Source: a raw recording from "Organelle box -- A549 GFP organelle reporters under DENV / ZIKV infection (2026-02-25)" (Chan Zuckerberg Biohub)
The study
Live A549 human lung adenocarcinoma cells, each well carrying one GFP-tagged organelle marker, were filmed in 3D on a spinning-disk confocal in two uninfected replicate wells, a Dengue-infected well and a Zika-infected well. The collection pairs organelle reporters with label-free phase so that infected and uninfected cells can be compared over time.

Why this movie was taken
It is one field of uninfected control well A4, one of 17 control fields with this marker (wells A4, B4). Left: GFP-tagged ATP1B3, a plasma-membrane marker, in grey. Right: label-free phase of the same field, one plane, reconstructed from brightfield. Only 4 frames, at 0, 6, 12 and 18 h after the first; 0.352 µm per pixel. No virus was added to this well, and no channel reports infection. GFP is a maximum projection that may not span the whole cell depth, shown with gamma 0.7 and fixed contrast; the brightest parts can saturate. Bleaching, drift and focus are uncorrected. Cells can move, divide or detach unseen between frames. The field was not chosen for what it shows and may be uneventful.

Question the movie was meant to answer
Without virus, do the distribution and brightness of the ATP1B3 signal, and the shape, number and arrangement of the cells, change over 18 h, and if so how?

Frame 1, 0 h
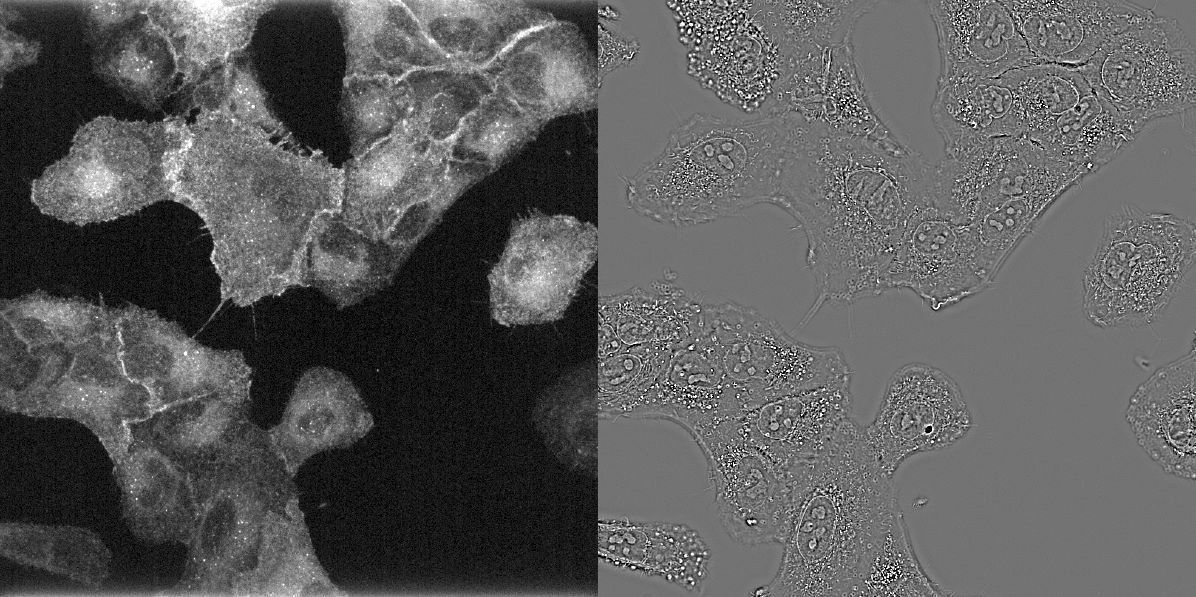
These A549 cells, an alveolar-type epithelial cancer line, carry GFP on ATP1B3, the β3 subunit of the Na⁺/K⁺-ATPase. From other work, β subunits help the catalytic α subunit fold, leave the ER and reach the plasma membrane, where the pump exports three Na⁺ for every two K⁺ imported, sustaining ion gradients, volume and membrane potential (PMC8192048). GFP here reports where the subunit is, not pump activity. With no virus added, the field shows how much membrane, cell shape and number drift on their own over 18 h.

The cells are spread and subconfluent, in islands with open substrate between them and a few loners. ATP1B3 covers their surfaces and is strongest along many cell–cell contacts, where two membranes lie together or overlap, so brightness there need not mean recruitment. The perinuclear glow in several cells is probably subunit in the secretory pathway, though thicker cell bodies add to it in projection; scattered puncta are probably endosomes or lysosomes. The broad central cell already spans the gap to the lower island with one thin membrane process, about 16 µm long, while a second ends in free space; these are filopodia or retraction fibres. Shorter strands bridge to its upper neighbour. In phase, most nuclei show rounded nucleoli, but the central cell's large nucleus holds elongated bars, either folds or early chromosome condensation. Two granular cells, one above and one at the lower left, have knobbly rims. No cell is clearly rounded for mitosis or dying.

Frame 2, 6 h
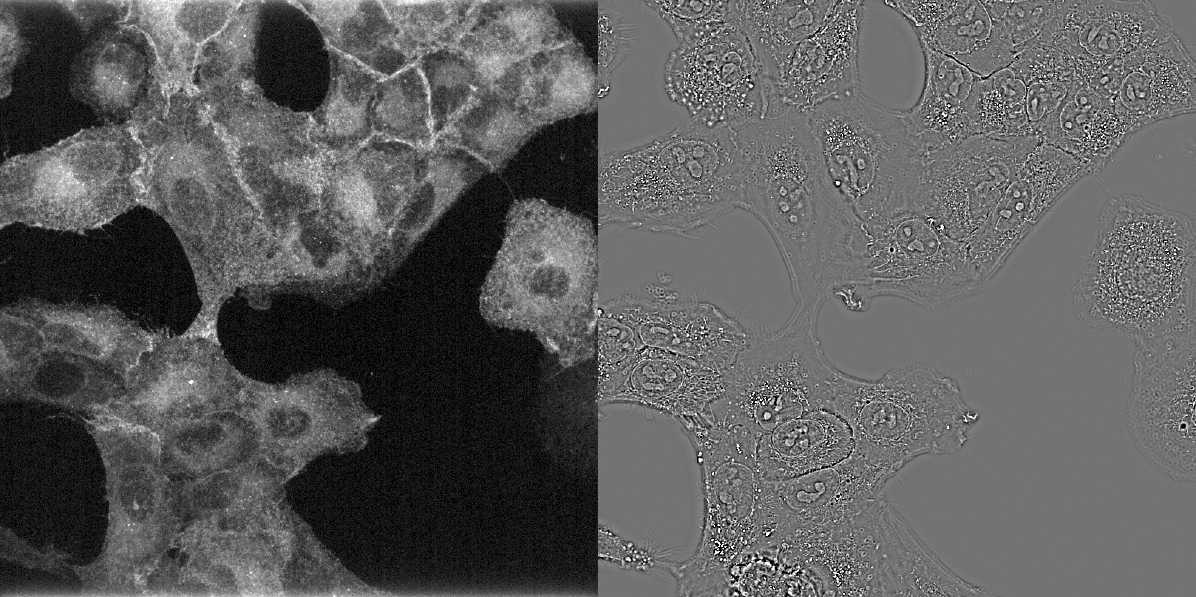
Over six hours the epithelial islands knit together by spreading and migration. The central cell's flank has drawn out into a narrow neck that joins the lower island close to where its thin process already landed at 0 h, so the first tether may have guided or anchored the advance. ATP1B3 is bright where they touch, probably from overlapping membranes. The small cell beside that island has spread and widened its contact with it. The neck's smooth, concave edges suggest actomyosin tension between adhesions.

Where one broad cell lay, two nuclei now flank a new ATP1B3-lined boundary. That cell probably divided, since both nuclei lie within its old outline and its single large nucleus had unusual bar-like contents at 0 h, but a neighbour may have moved in; the gap between frames hides which. The isolated right-hand cell has also enlarged, its nucleus now stands out as a dark area in ATP1B3, and a thin strand ties it to the upper island.

ATP1B3 still marks surfaces, contacts and perinuclear pools, so its location is largely stable while the contacts remodel. Its brightest puncta are sparser, at roughly half their 0 h density, from changed trafficking or a focus difference. At the bottom edge, a compact, high-contrast cell in phase may be rounding for mitosis or dying.

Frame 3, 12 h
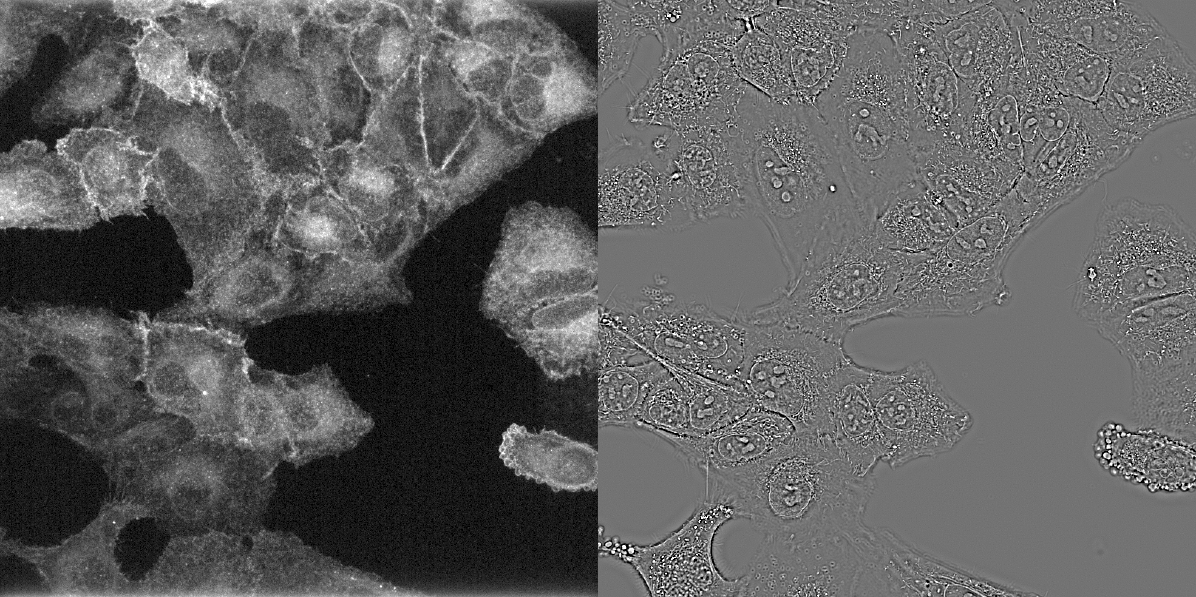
The islands keep merging by spreading and migration. The narrow neck has become a broad contact: a cell body with its nucleus now sits just above it, and ATP1B3 lines the upper margin of the lower-island cell it meets. Cells have also closed the gap at the top of the upper island, so the monolayer is filling without virus. Merging is not uniform: a new hole of about 220 µm² has opened low in the lower island, so cells there have pulled apart.

The right-hand cell may have divided: two nuclei now lie side by side across a straight ATP1B3-lined boundary, within much the same footprint. A neighbour arriving from the field edge, where a bright ATP1B3 margin already lay at 6 h, is the alternative. The strand from this cell to the upper island persists. At the left, a compact cell with strong ATP1B3 margins now sits between the broad cell and its neighbour, either a daughter or an arrival. Its edges probably look bright because membrane is folded or overlapping.

A compact cell with a knobbly, bleb-like rim has appeared at lower right; it could be stressed, dying or respreading, though two cells already had knobbly rims at 0 h. The compact cell at the bottom edge is no longer identifiable; a granular cell now beside the new hole might be it, so its fate is unresolved. ATP1B3 still marks surfaces, contacts and perinuclear pools, with brightness varying between cells.

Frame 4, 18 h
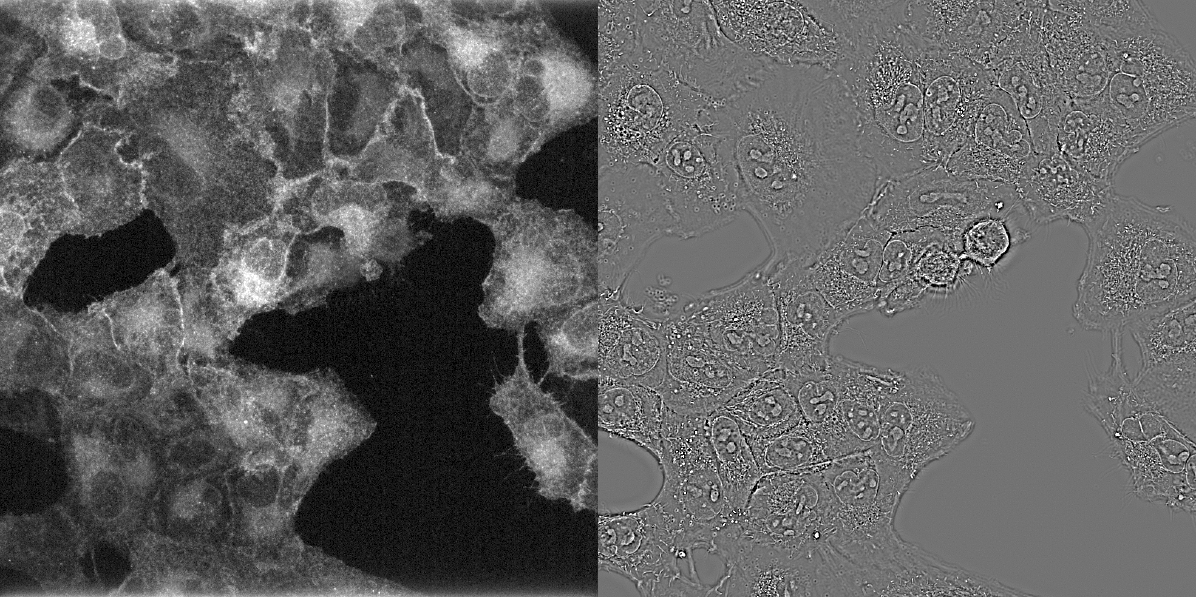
The epithelial islands have joined into one connected sheet that covers a little under three-quarters of the field, around a large space still open on the right. The right-hand cells now touch the upper island where a thin strand linked them at 6 and 12 h. The left-hand gap, open at 12 h, has shrunk to an enclosed hole of about 1000 µm² as bordering cells advanced, and the smaller hole low in the lower island is closing. Spreading and migration probably account for most of this, with division adding cells: nuclei in the lower island rise from about ten to about fifteen, though arrivals could contribute.

The compact left-hand cell has flattened, and its ragged ATP1B3 margins have thinned to fine contact lines, which supports folded or overlapping membrane as the source of their earlier brightness. The blebbing cell at lower right probably respread, perhaps after dividing: flat cells with fine processes now lie there, making death less likely unless others replaced it.

At the upper island's free edge, two rounded bodies in phase, joined at a narrow point and fringed by thin fibres like those left by mitotic rounding, are probably new daughters, though dying cells are possible. ATP1B3 still marks surfaces, contacts and perinuclear pools, one especially bright. Without virus, the sheet reorganises substantially while the marker's distribution stays broadly stable.

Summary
A549 epithelial cells hold together in islands while they spread, migrate and divide. GFP-ATP1B3 shows where the Na⁺/K⁺-ATPase β3 subunit lies in them, not how fast the pump runs. At 0 h the islands are separate apart from one thin process spanning the gap, with ATP1B3 on cell surfaces, along contacts and in perinuclear pools that are probably partly secretory. By 6 h a narrow neck joins the upper and lower islands near where that process landed, and the central cell has probably divided. By 12 h the neck is a broad contact, the upper island has closed a gap while a small hole has opened in the lower one, and two nuclei flank an ATP1B3-lined boundary in the right-hand cell's place, from division or an arrival. A blebbing cell lies below. By 18 h the right-hand cells have joined the upper island where a strand had linked them, and the left-hand gap is an enclosed hole, though a large space remains open on the right. Flat cells occupy the blebbing cell's place, and two rounded bodies at the upper island's edge are probably daughters.

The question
Partly answered. Cell shape and arrangement clearly change without virus: islands bridge between 0 and 6 h, broaden their contact by 12 h and enclose a hole by 18 h, while cell cover rises from about 55% to a little under 75% of the field. Visible nuclei rise from about 25 to about 38, but six-hour gaps and cells crossing the field edge mix division with migration. ATP1B3 keeps the same broad distribution in all four frames, while individual contacts brighten, thin or move as cells rearrange. Mean brightness over the cells stays within about 10%, with a slight fall by 18 h; the brightest puncta drop by nearly half between 0 and 6 h and then hold. Uncorrected bleaching and focus, plus projection through cells of changing thickness, prevent a firm cause for either. Two other uninfected fields also fill in and have fewer bright puncta per cell area at 18 h than at 0 h, but this remains a small sample.

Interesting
1. ATP1B3-rich contacts vary from broad and ragged (0 h, left of the central cell) to long and straight (upper island, already at 0 h and again at 12 h). They could reflect overlapping membranes and taut, mature junctions respectively, or binding between β subunits of neighbouring cells, known in other epithelia (PMC8192048); moderately confident of the first. Test with 3D stacks, a general membrane dye, E-cadherin staining and laser cuts of junctions.

2. Neighbouring cells differ in perinuclear ATP1B3, strikingly so at 18 h. This could mean uneven expression, slow ER exit of β3 lacking enough α partner, or simply taller cell bodies; low confidence. Test with ER and Golgi markers, a volume dye and α-subunit co-expression.

3. Thin strands preceded broad contact twice: between the islands (0 to 6 h) and between the right-hand cell and the upper island (6 and 12 h, joined by 18 h). Others link the right-hand cell to the cell below at 18 h. They could guide later contact, or be retraction fibres or division remnants; confident of the order, low confidence in the cause. Test by imaging every few minutes with an actin reporter, and by inhibiting formins or Arp2/3.

